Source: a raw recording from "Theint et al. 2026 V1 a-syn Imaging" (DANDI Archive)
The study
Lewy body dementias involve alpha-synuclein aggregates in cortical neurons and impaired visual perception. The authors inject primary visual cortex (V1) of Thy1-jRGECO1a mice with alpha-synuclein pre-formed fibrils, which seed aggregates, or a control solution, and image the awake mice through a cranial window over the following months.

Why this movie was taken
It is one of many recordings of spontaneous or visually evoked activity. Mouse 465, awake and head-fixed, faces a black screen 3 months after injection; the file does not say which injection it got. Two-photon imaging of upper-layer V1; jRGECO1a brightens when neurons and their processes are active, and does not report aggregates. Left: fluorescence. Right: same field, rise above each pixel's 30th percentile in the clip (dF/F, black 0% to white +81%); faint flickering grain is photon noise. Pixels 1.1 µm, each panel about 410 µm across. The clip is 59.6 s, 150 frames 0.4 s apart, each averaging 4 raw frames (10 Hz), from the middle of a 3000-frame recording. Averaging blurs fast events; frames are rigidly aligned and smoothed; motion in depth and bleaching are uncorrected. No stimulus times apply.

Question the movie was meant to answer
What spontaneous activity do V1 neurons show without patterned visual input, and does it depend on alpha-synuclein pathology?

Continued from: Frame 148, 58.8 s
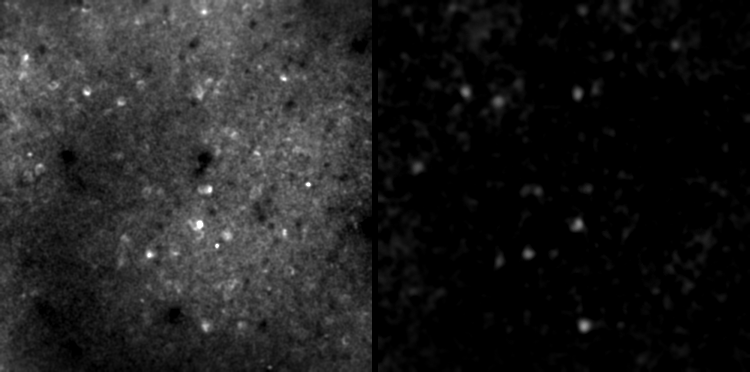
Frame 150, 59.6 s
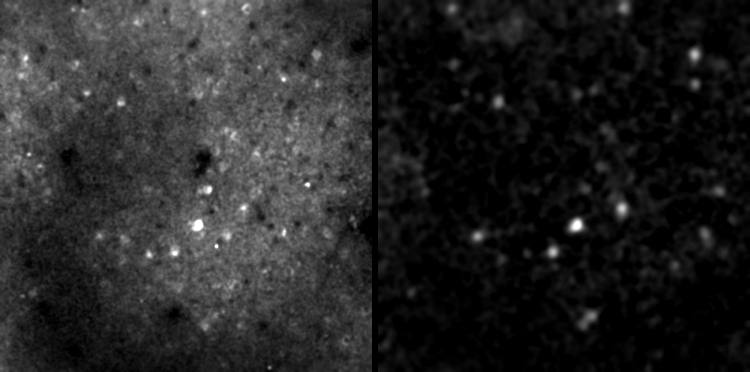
The network stays in a sparse phase to the end of the clip, with the active set turning over within 0.8 s and only a faint diffuse rise that eases by 59.6 s. One neuron diagonally above the cell below the vessel brightens at 59.2 s and strengthens by 59.6 s. The vessel cell's paired bodies and an upper-field ring were still visible at its onset, so a local spike burst is likely there.

The second step is more ambiguous. The cell below the vessel rises over both samples to become the strongest in the field, two bodies near one upper margin appear, and one low soma replaces its fading neighbour. The upper ring vanishes in raw fluorescence, so a small depth shift may contribute. However, other steadily bright cells do not sharpen with the cell below the vessel, which makes firing the likelier reason for its rise.

Across the clip, sparse firing alternates with shared active phases. Focus changes alter which somata stand out, but they do not rise and fall with the neuropil, so the shared phases are probably mainly neural. Without the injection identity or a comparison animal, none of this can be linked to alpha-synuclein.

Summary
Upper-layer V1 pyramidal neurons fire in short bursts. Calcium entering with the spikes brightens jRGECO1a, then is cleared. Synchronous synaptic and axonal input brightens the neuropil between them. Over the clip, sparse firing alternated with shared active phases. Lulls came near 5, 8–10, 14.4–18, 19.2, 22–23, 26–27.6, 30.4, 36.4–37.2, 48.4, 49.2 and 55.6–56.8 s. Broad neuropil rises peaked near 2.4, 6.8, 20.8, 25.6, 28.4 and 29.2 s, then were larger and longer: 32–36 s with two brief dips, a mostly raised state from 38 to 47.6 s, the maximum of about 23% at 50.4 s, and 52.4–55.2 s. Weak or single-sample rises came near 13, 18.4 and 57.2 s. Different neurons led each phase, often changing within 0.4–0.8 s, which fits shared input bringing only a few cells at a time to strong firing. The lower-flank neuropil stood above the rest in most samples from 32.4 to about 43 s and again near 50–52 s. Small depth shifts changed how bright individual cells looked, as at 14.4 and 26.0 s, but were not tied to the neuropil level. Most collapses were no faster than calcium clearance, since jRGECO1a signals halve in about 0.11–0.18 s in Thy1 mice (PMC6181368).

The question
The movie answers partly. It shows that V1 neurons are active without patterned input: isolated bursts on a quiet background (16.8, 23.2 s), neurons taking over from one another (52.4–54.0 s), and diffuse rises lasting from under a second to several seconds (57.2, 20.8, 32–36 s). The lower-flank neuron's bursts at 38.8, 40.4 and 52.4 s are among the firmest evidence, because its brightness does not follow focus. The shared rises are also fairly firm: small steady puncta and dark vessels change little while the neuropil brightens, which argues against a change in illumination or stray light. Neuropil in mouse V1 is known to fluctuate together over at least 200 µm (PMC5519560). Slow baseline drift after about 30 s leaves their absolute size uncertain. Whether activity depends on alpha-synuclein is not answered at all: the injection is unknown and aggregates are invisible. Similar field-wide fluctuations appear in this mouse a month earlier and in a second mouse, but their injections are not stated either.

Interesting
1. Shared neuropil rises occur without a matching change of focus, so a common neural drive is the likelier cause. Confidence is moderate, because focus is judged from only a few bright cells and arousal was not available. Record running, pupil size and a calcium-independent structural label together.

2. The lower-flank neuropil stayed raised for about 10 s, with a chain of somata beside a probable small vessel (34.0 s). This could be sustained local drive, or a displacement: the vessel became clearer at 32.8 s, as the rise began, and remained visible afterwards. Confidence is low. Image several depths and label the vessels, checking whether the same patch recurs.

3. Steadily bright bodies may be of different kinds. The cell below the vessel brightened strongly at 16.8, 53.2 and 59.6 s, suggesting a living neuron. Small puncta stayed bright yet nearly silent, perhaps lysosomal indicator, which is known for jRGECO1a (PMC4846379, PMC6181368), or lipofuscin. Confidence is moderate that they differ, low on identity. Test with spectral imaging, then histology for LAMP1 and phosphorylated alpha-synuclein.

